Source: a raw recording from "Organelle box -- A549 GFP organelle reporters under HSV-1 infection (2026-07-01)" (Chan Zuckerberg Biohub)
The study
Live A549 human lung adenocarcinoma cells, each well carrying one GFP-tagged organelle marker, are filmed uninfected or with mCherry-tagged herpes simplex virus 1 (HSV-1) added at MOI 3. The collection pairs organelle reporters with label-free phase, virus and DNA images.

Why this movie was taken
It is one of 16 fields from infected well B1 for the NPM1 marker; 9 fields from well A1 are the uninfected control. Nobody selected it for what it shows. Top left: GFP-tagged NPM1 (nucleolus marker), a maximum projection that may not span the cells' whole depth. Top right: label-free phase, one plane. Bottom left: the virus's mCherry, which fills infected cells, one plane. Bottom right: Hoechst (DNA), one plane. Spinning-disk confocal, 0.351 µm per pixel. Seven frames, at 0, 3, 6, 9, 12, 15 and 18 h after virus was added; cells can move, divide or detach unseen between frames. Fluorescence is shown with gamma 0.7 and fixed contrast; the brightest parts can saturate. Bleaching, drift and focus are uncorrected. Fields of one well may overlap and are not independent replicates.

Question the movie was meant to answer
Do the NPM1 signal, DNA, cell shape and virus mCherry change over 18 h after virus is added, and if so when and in which cells?

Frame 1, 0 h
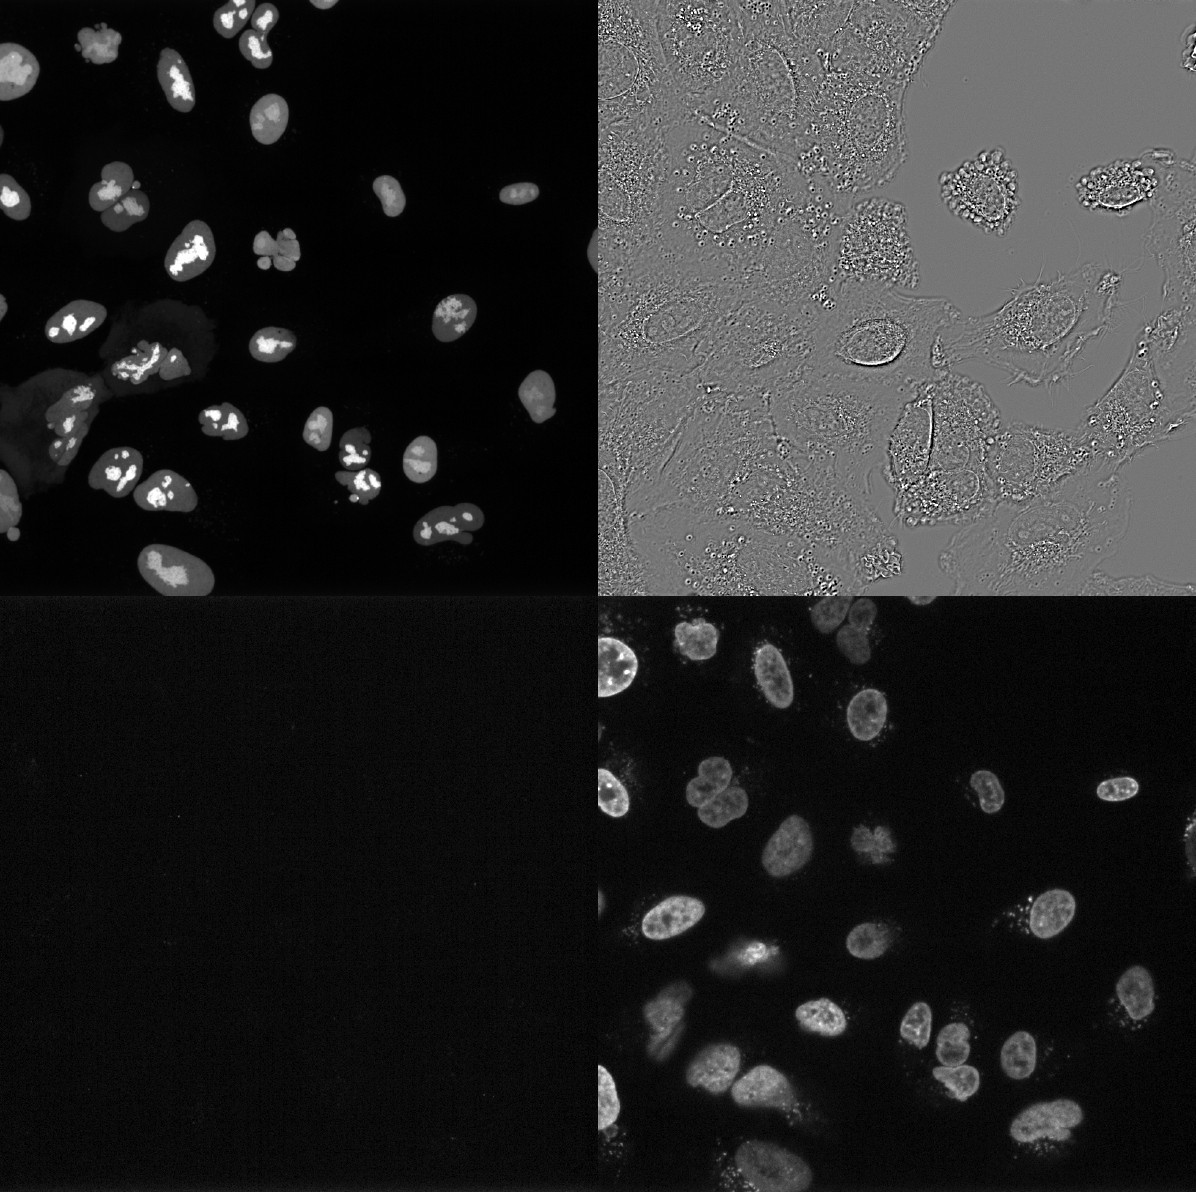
These A549 lung cancer cells are in their pre-expression state: virus has just been added, and no cell yet shows mCherry above background. This doesn't exclude particles binding or entering, because the reporter must first be made from the viral genome.

NPM1 is an abundant protein of the nucleolus's outer granular component, where ribosomal subunits mature. It is held there by multivalent binding to ribosomal RNA and arginine-rich proteins (PMC4786410) and exchanges with a nucleoplasmic pool. Here most nuclei hold one to several bright, irregular nucleoli over a dimmer nucleoplasm, as expected of cells making ribosomes. Hoechst is weaker in patches within many nuclei, probably where nucleoli exclude chromatin.

HSV-1 replicates its DNA in the nucleus. In other work, its replication compartments expand and push chromatin to the margin (PMC5378911), and infection redistributes nucleolar proteins including NPM1 (PMC3019417), so NPM1 can report when the virus remodels its host nucleus.

The population is uneven before any viral expression. Several nuclei are lobed or fragmented, and some have weak NPM1 contrast. Two touching cells with lobed nuclei carry faint NPM1 through their cytoplasm; they are probably sisters that have just divided and are still re-importing it, since pairs in the uninfected well look the same, though high reporter expression is possible. Most cells spread in a sheet with a free edge, but a few are compact and granular, probably stressed. These features cannot later be credited to infection.

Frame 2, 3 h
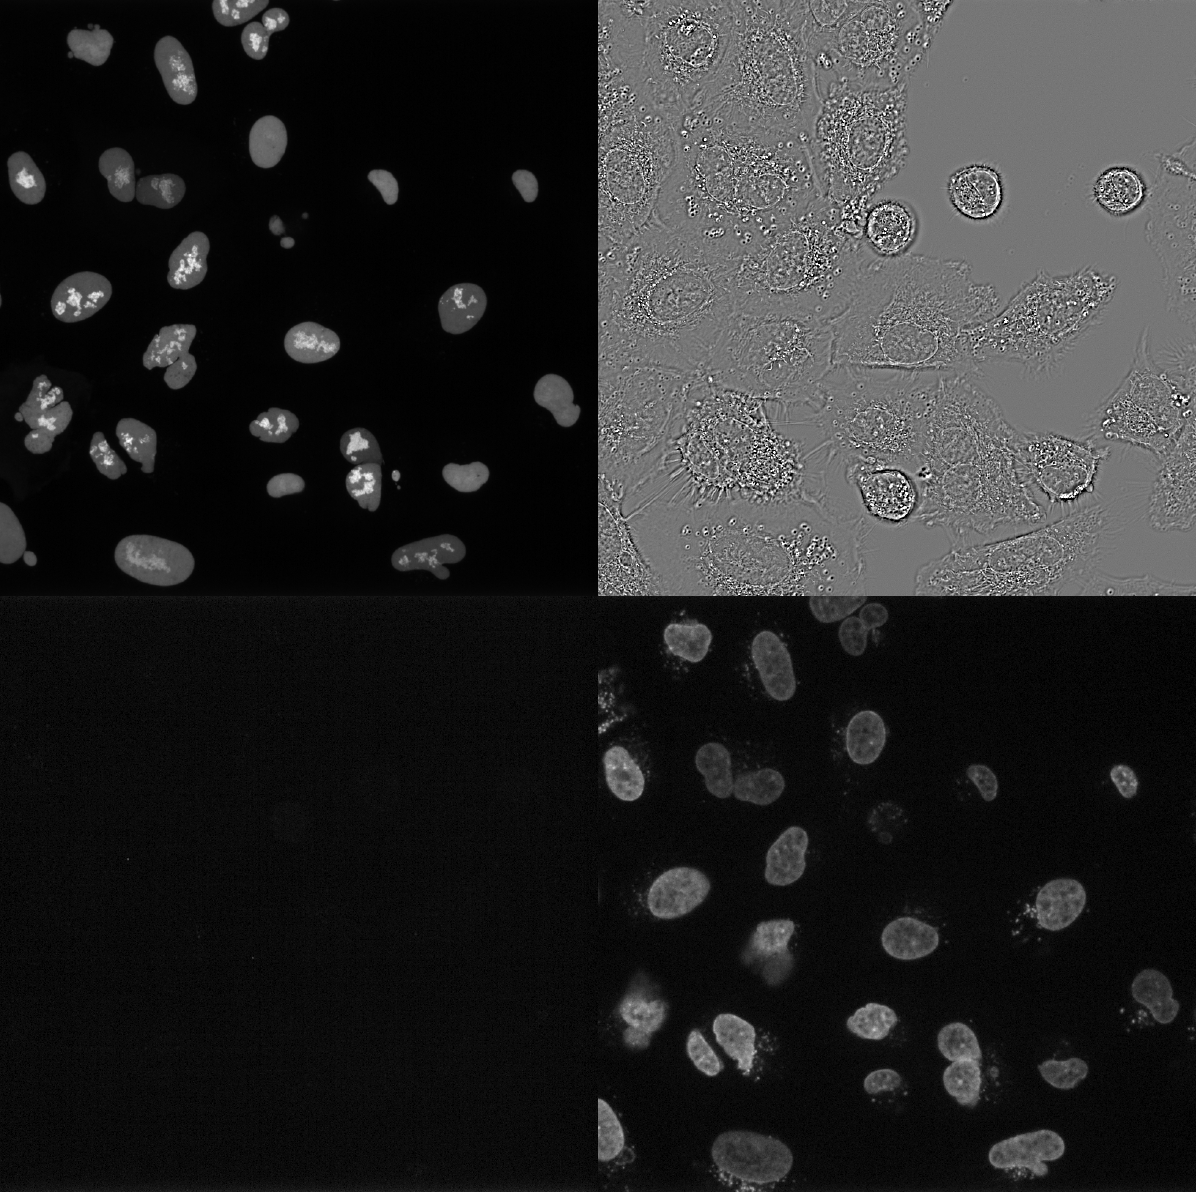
NPM1 is leaving the nucleoli before any clear viral mCherry appears. In most nuclei the compact nucleoli have become dimmer, lacier clusters while the nucleoplasm stays labelled. Several nuclei that began with weak contrast are now almost uniform: about a third have little nucleolar contrast left, where none lacked it at 0 h. Bleaching alone would not break up these shapes or lower their contrast with the nucleoplasm, so NPM1 has lost some of its hold in the granular component.

Two uninfected fields imaged the same way keep compact, bright nucleoli over these three hours, which argues against light or Hoechst as the cause. Early HSV-1 activity is the likelier one, since expression can precede detectable reporter. In other work the viral protein UL24 alone can displace NPM1 (PMC3019417); whether UL24 or faltering ribosome production acts here is not shown. Hoechst shows no consistent chromatin margination, so replication compartments are not evident.

Several cells near the free edge have rounded up. One, whose nucleus was already fragmented, now holds only small NPM1 bodies and speckled DNA, perhaps because it is dying or because much of its nucleus lies outside the imaged depth. Three rounded cells beyond the edge, this one most, carry a slight mCherry excess that neighbouring spread cells lack; it could be the first viral expression or autofluorescence of a thick cell. Cytoplasmic NPM1 has also faded in the two touching cells, as expected if they are completing nuclear import after division.

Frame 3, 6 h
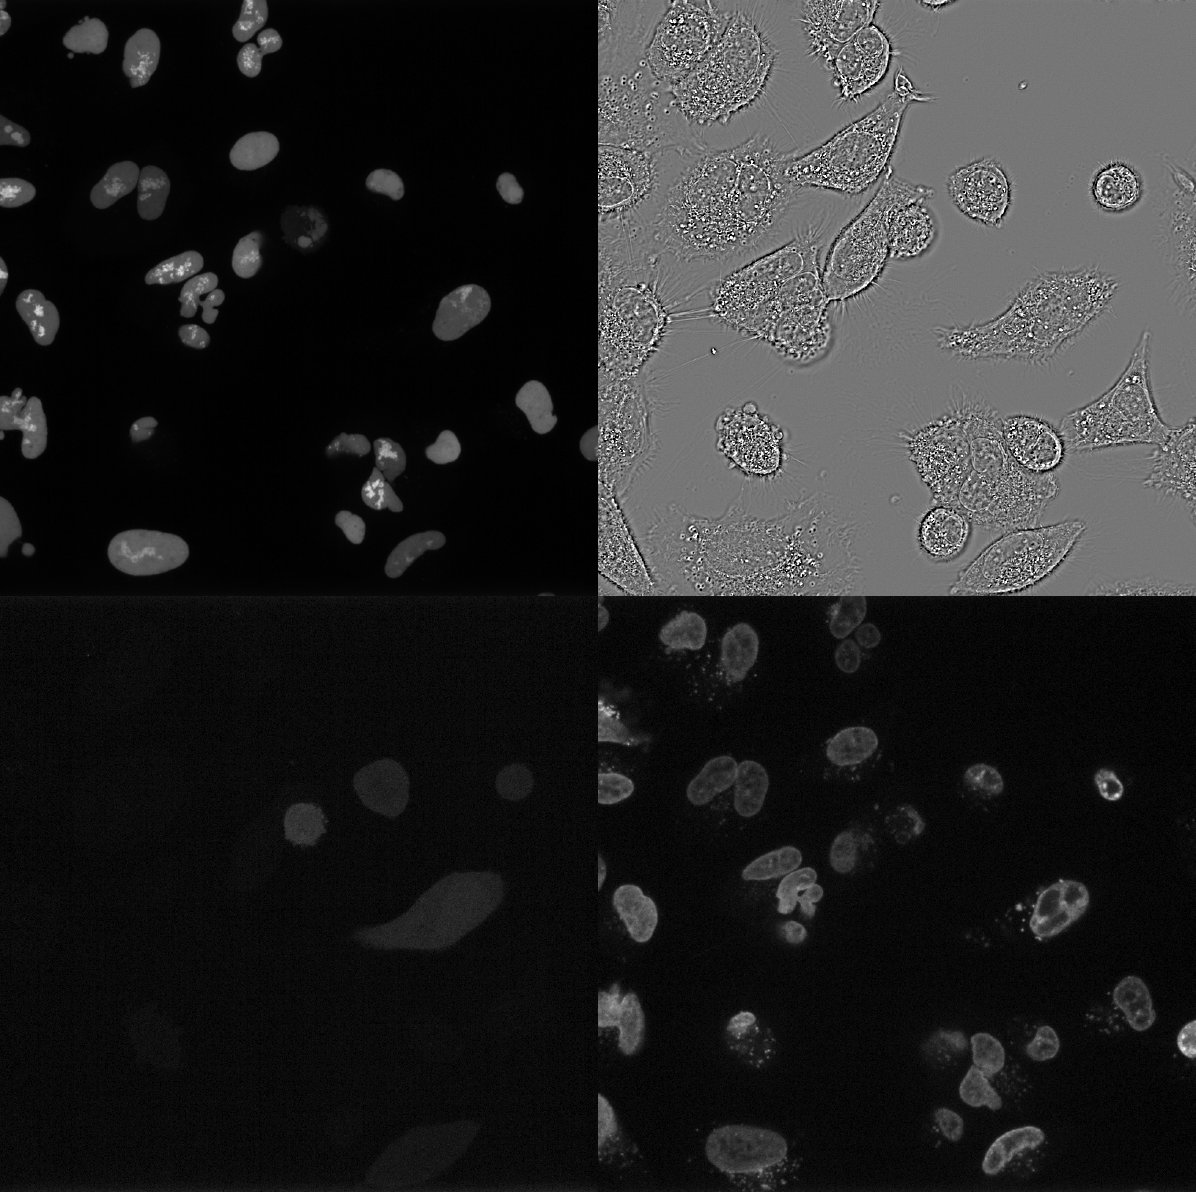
Viral gene expression is now detectable, and some infected nuclei are being rebuilt around probable replication compartments. mCherry fills the elongated cell beyond the sheet edge, three compact cells nearby and, more faintly, a spindle-shaped cell. In the elongated cell's nucleus, large Hoechst-poor domains have opened, chromatin is squeezed into a rim and strands, and its formerly distinct nucleoli are reduced to a faint cap at the periphery with NPM1 mostly nucleoplasmic. Two of the compact cells have similar Hoechst-poor holes inside bright rims, and the spindle-shaped cell shows a milder version, so the change is not confined to one nucleus.

The three compact cells are the ones that carried a slight haze at 3 h, so that haze was probably early viral expression. The fragmented one is the brightest, and NPM1 now spreads dimly through much of it, suggesting partial nuclear envelope failure.

Many nuclei without clear mCherry keep lacy nucleoli, while others have uniform NPM1 with ordinary chromatin; NPM1 dispersal alone therefore comes too early to be scored by the reporter. The sheet has also retracted into separated cells, including ones without clear mCherry. Uninfected cells are instead spreading and closing their gaps at this time, so early infection or exposure to the inoculum explains the retraction better than imaging stress, although one compact mCherry-positive cell has partly respread.

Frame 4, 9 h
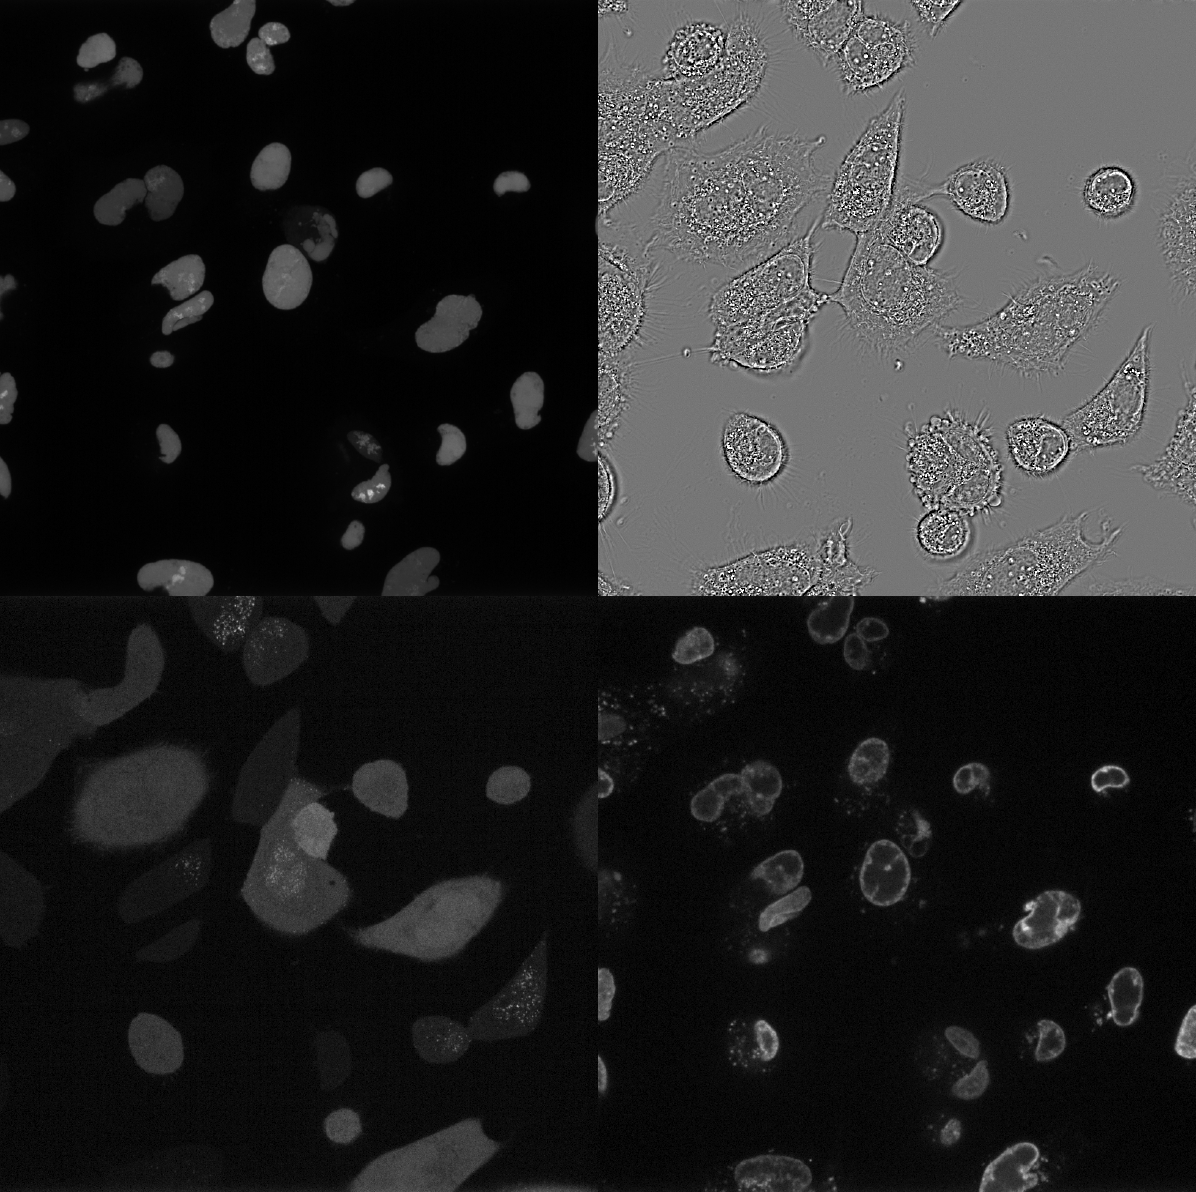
Infection has moved from a few cells to most of the field. About 20 of 26 nuclei now lie in mCherry-positive cells, though in very different amounts, as expected when cells start viral expression at different times. Chromatin has been pushed into a thin Hoechst rim in many nuclei, most clearly in the central cell, consistent with expanding replication compartments. NPM1 fills these Hoechst-poor interiors almost evenly, so it has left the nucleoli without being shut out of the remodelled space.

The triangular cell and the spindle-shaped cell near the centre already had uniform NPM1 at 6 h without clear mCherry. Both now express it, so NPM1 dispersal was probably an early sign of infection in at least these cells. Conversely, nucleoli persist best in cells with the faintest mCherry, including the clustered cell and the large cell below it.

Several cells show mCherry puncta, and in the triangular cell, its compact neighbour and a cell beside the sheet most of them fall within the chromatin rim. They are therefore probably inside the nucleus, as viral assembly sites or aggregates of viral protein, although one plane cannot fully exclude overlying structures. Many infected cells remain spread, so nuclear takeover doesn't require rounding.

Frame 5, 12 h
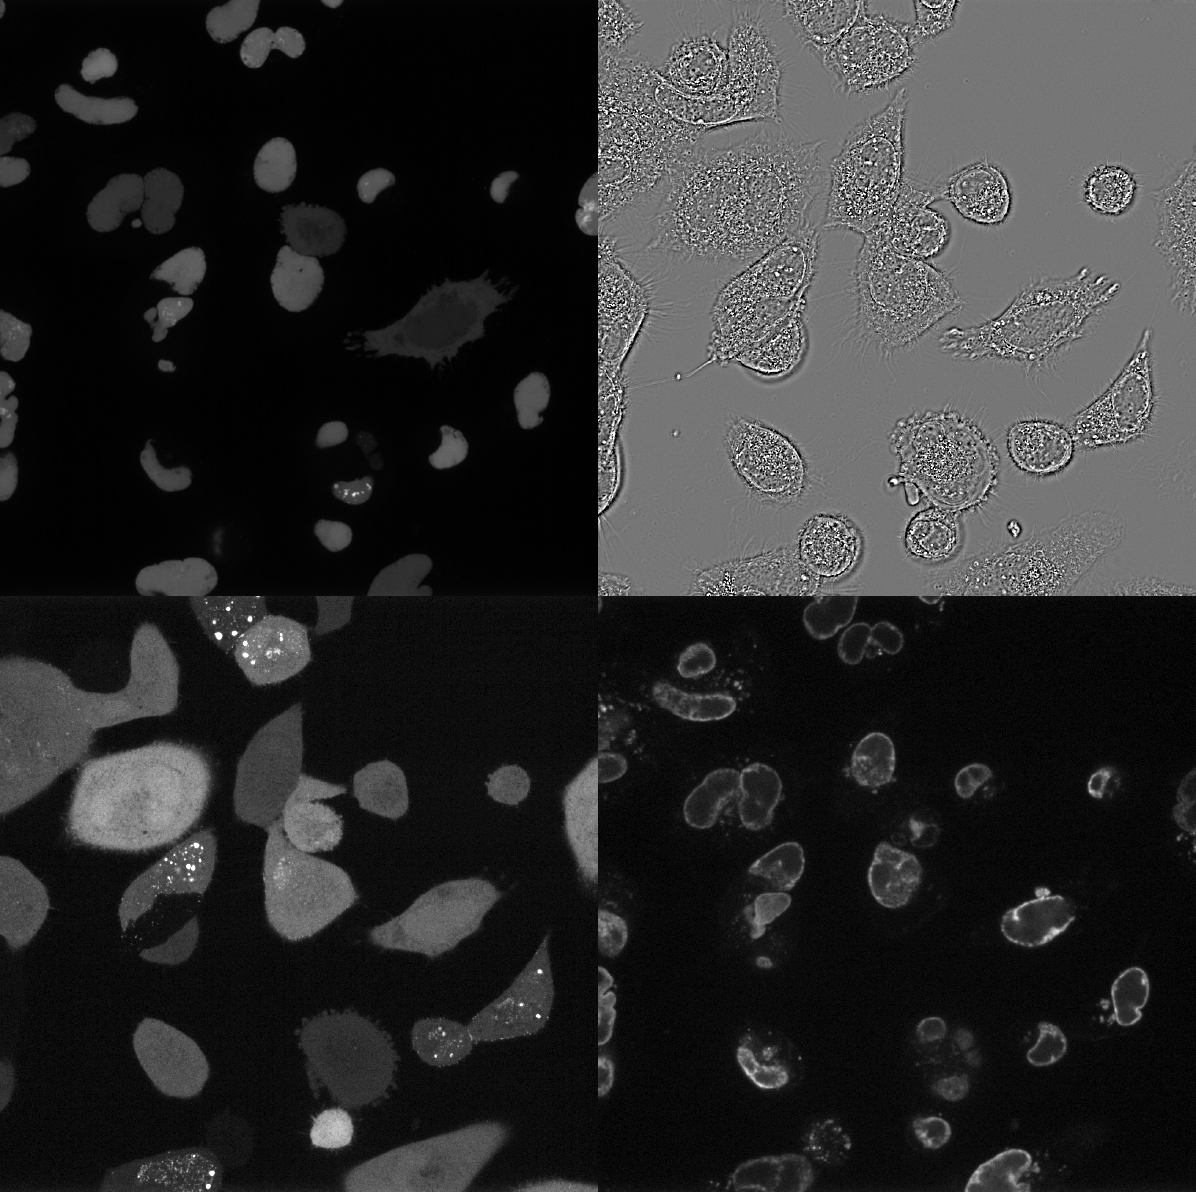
The elongated cell has lost its nuclear confinement of NPM1 while the cell itself still holds together. NPM1 now fills its cytoplasm and is weaker in the nucleus, at about 0.7 of the cytoplasmic level, whereas at 9 h its cytoplasm was almost dark. mCherry remains inside, so the plasma membrane hasn't grossly ruptured. The chromatin rim persists with a bleb beside it, so I suspect a leaking envelope or failed nuclear import rather than complete nuclear breakdown; in other work HSV-1 dilates nuclear pores and impairs the envelope (PMC6584977). The compact cell with the fragmented nucleus shows the same spread more fully. Most other infected nuclei still hold NPM1.

Viral expression keeps rising and now reaches almost every cell, most strongly in the small compact cell beside the clustered cell and in the large spread cell with two apposed nuclei. NPM1 dispersal follows it: the large cell below has now lost its nucleolar caps as mCherry puncta brightened, whereas bright nucleoli remain in a nucleus of the weakly mCherry-positive clustered cell and in one that seems to lie in an mCherry-negative gap between neighbours.

In several cells, some puncta have become larger, round bodies. Many lie inside the nucleus or against its chromatin rim, and some coincide with small NPM1-free holes there, which favours intranuclear viral-protein bodies over cytoplasmic vesicles. Tagged HSV-1 capsid protein can aggregate in nuclei in this way (PMC3432071), but the record doesn't say what the mCherry is attached to.

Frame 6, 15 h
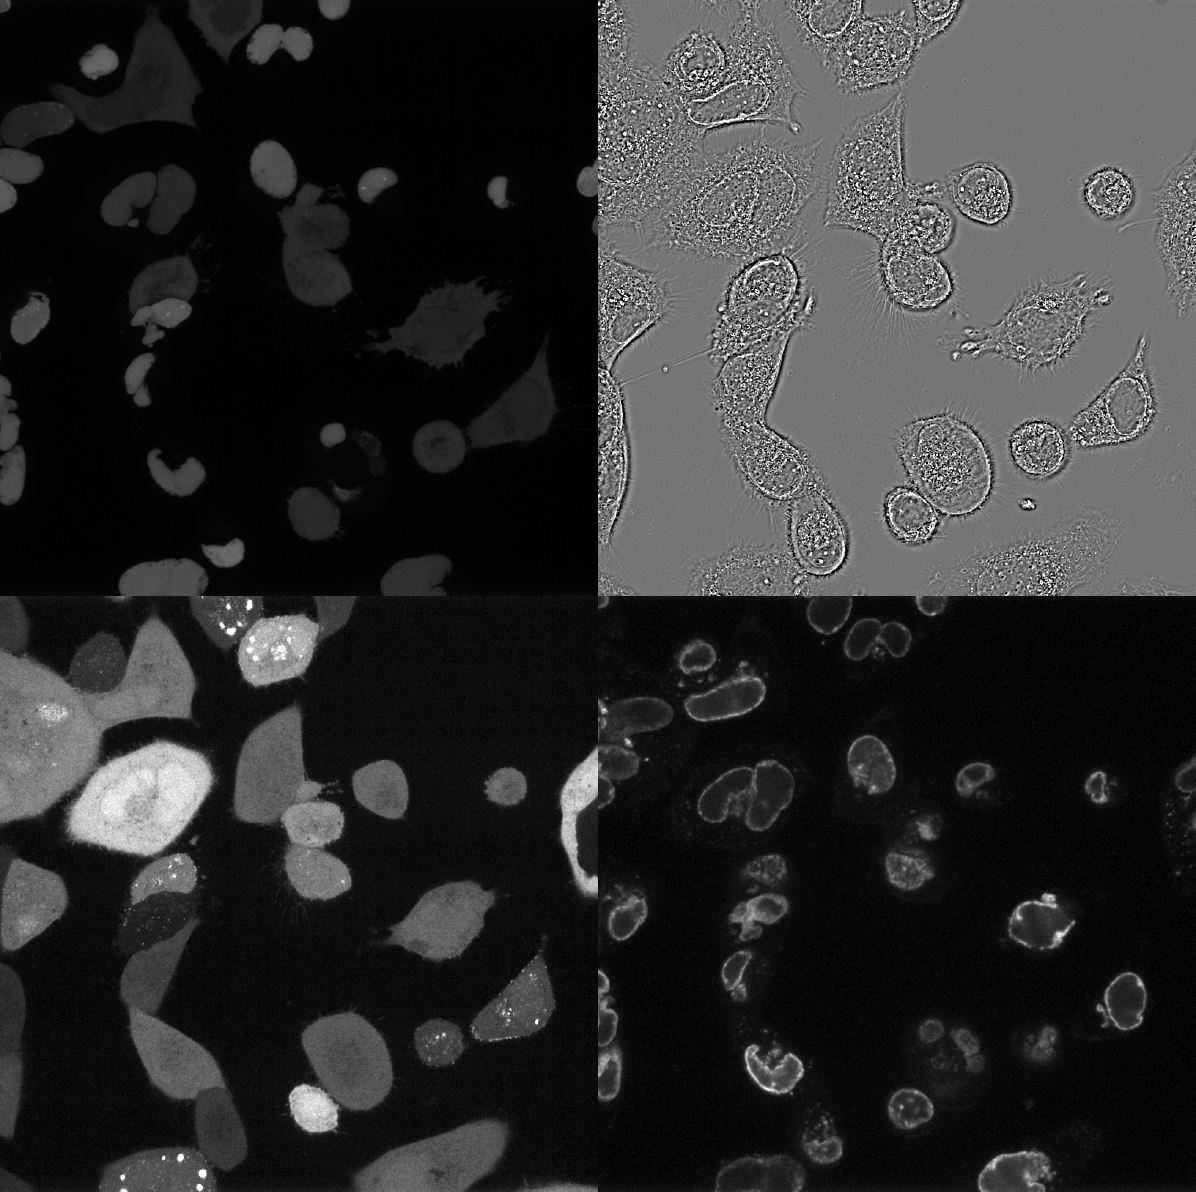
Loss of nuclear NPM1 confinement has spread from isolated cells to many. NPM1 newly fills the branched cell beside the sheet, a cell at its upper edge, the triangular cell and its compact neighbour, the lower of the two touching central cells (its fragmented partner leaked earlier), the cell above the former mCherry gap, and the very bright compact cell beside the clustered cell. Chromatin rims persist in the branched and triangular cells, favouring a leaky envelope or failed import over complete nuclear breakdown. In the branched cell NPM1 is weaker in the nucleus than around it, as in the elongated cell at 12 h. The lower central cell has contracted, leaving retraction fibres, and its Hoechst is mottled, either an early death response or a nucleus lifted partly out of the single plane. All still retain mCherry, so gross plasma-membrane rupture remains unlikely.

Leakage doesn't simply track reporter level: the large cell keeps NPM1 in its two nuclei, while the compact cell of nearly equal mCherry and several weaker cells have released it. Time since infection or individual envelope damage may matter more.

In the clustered cell, mCherry has risen and the bright nucleoli have largely disappeared. Its crescent-shaped nucleus looks dim, but its Hoechst is also missing from the plane and the cytoplasm stays dark, so it has more likely shifted out of the imaged depth than leaked. The formerly mCherry-negative gap now carries faint signal, consistent with late expression there.

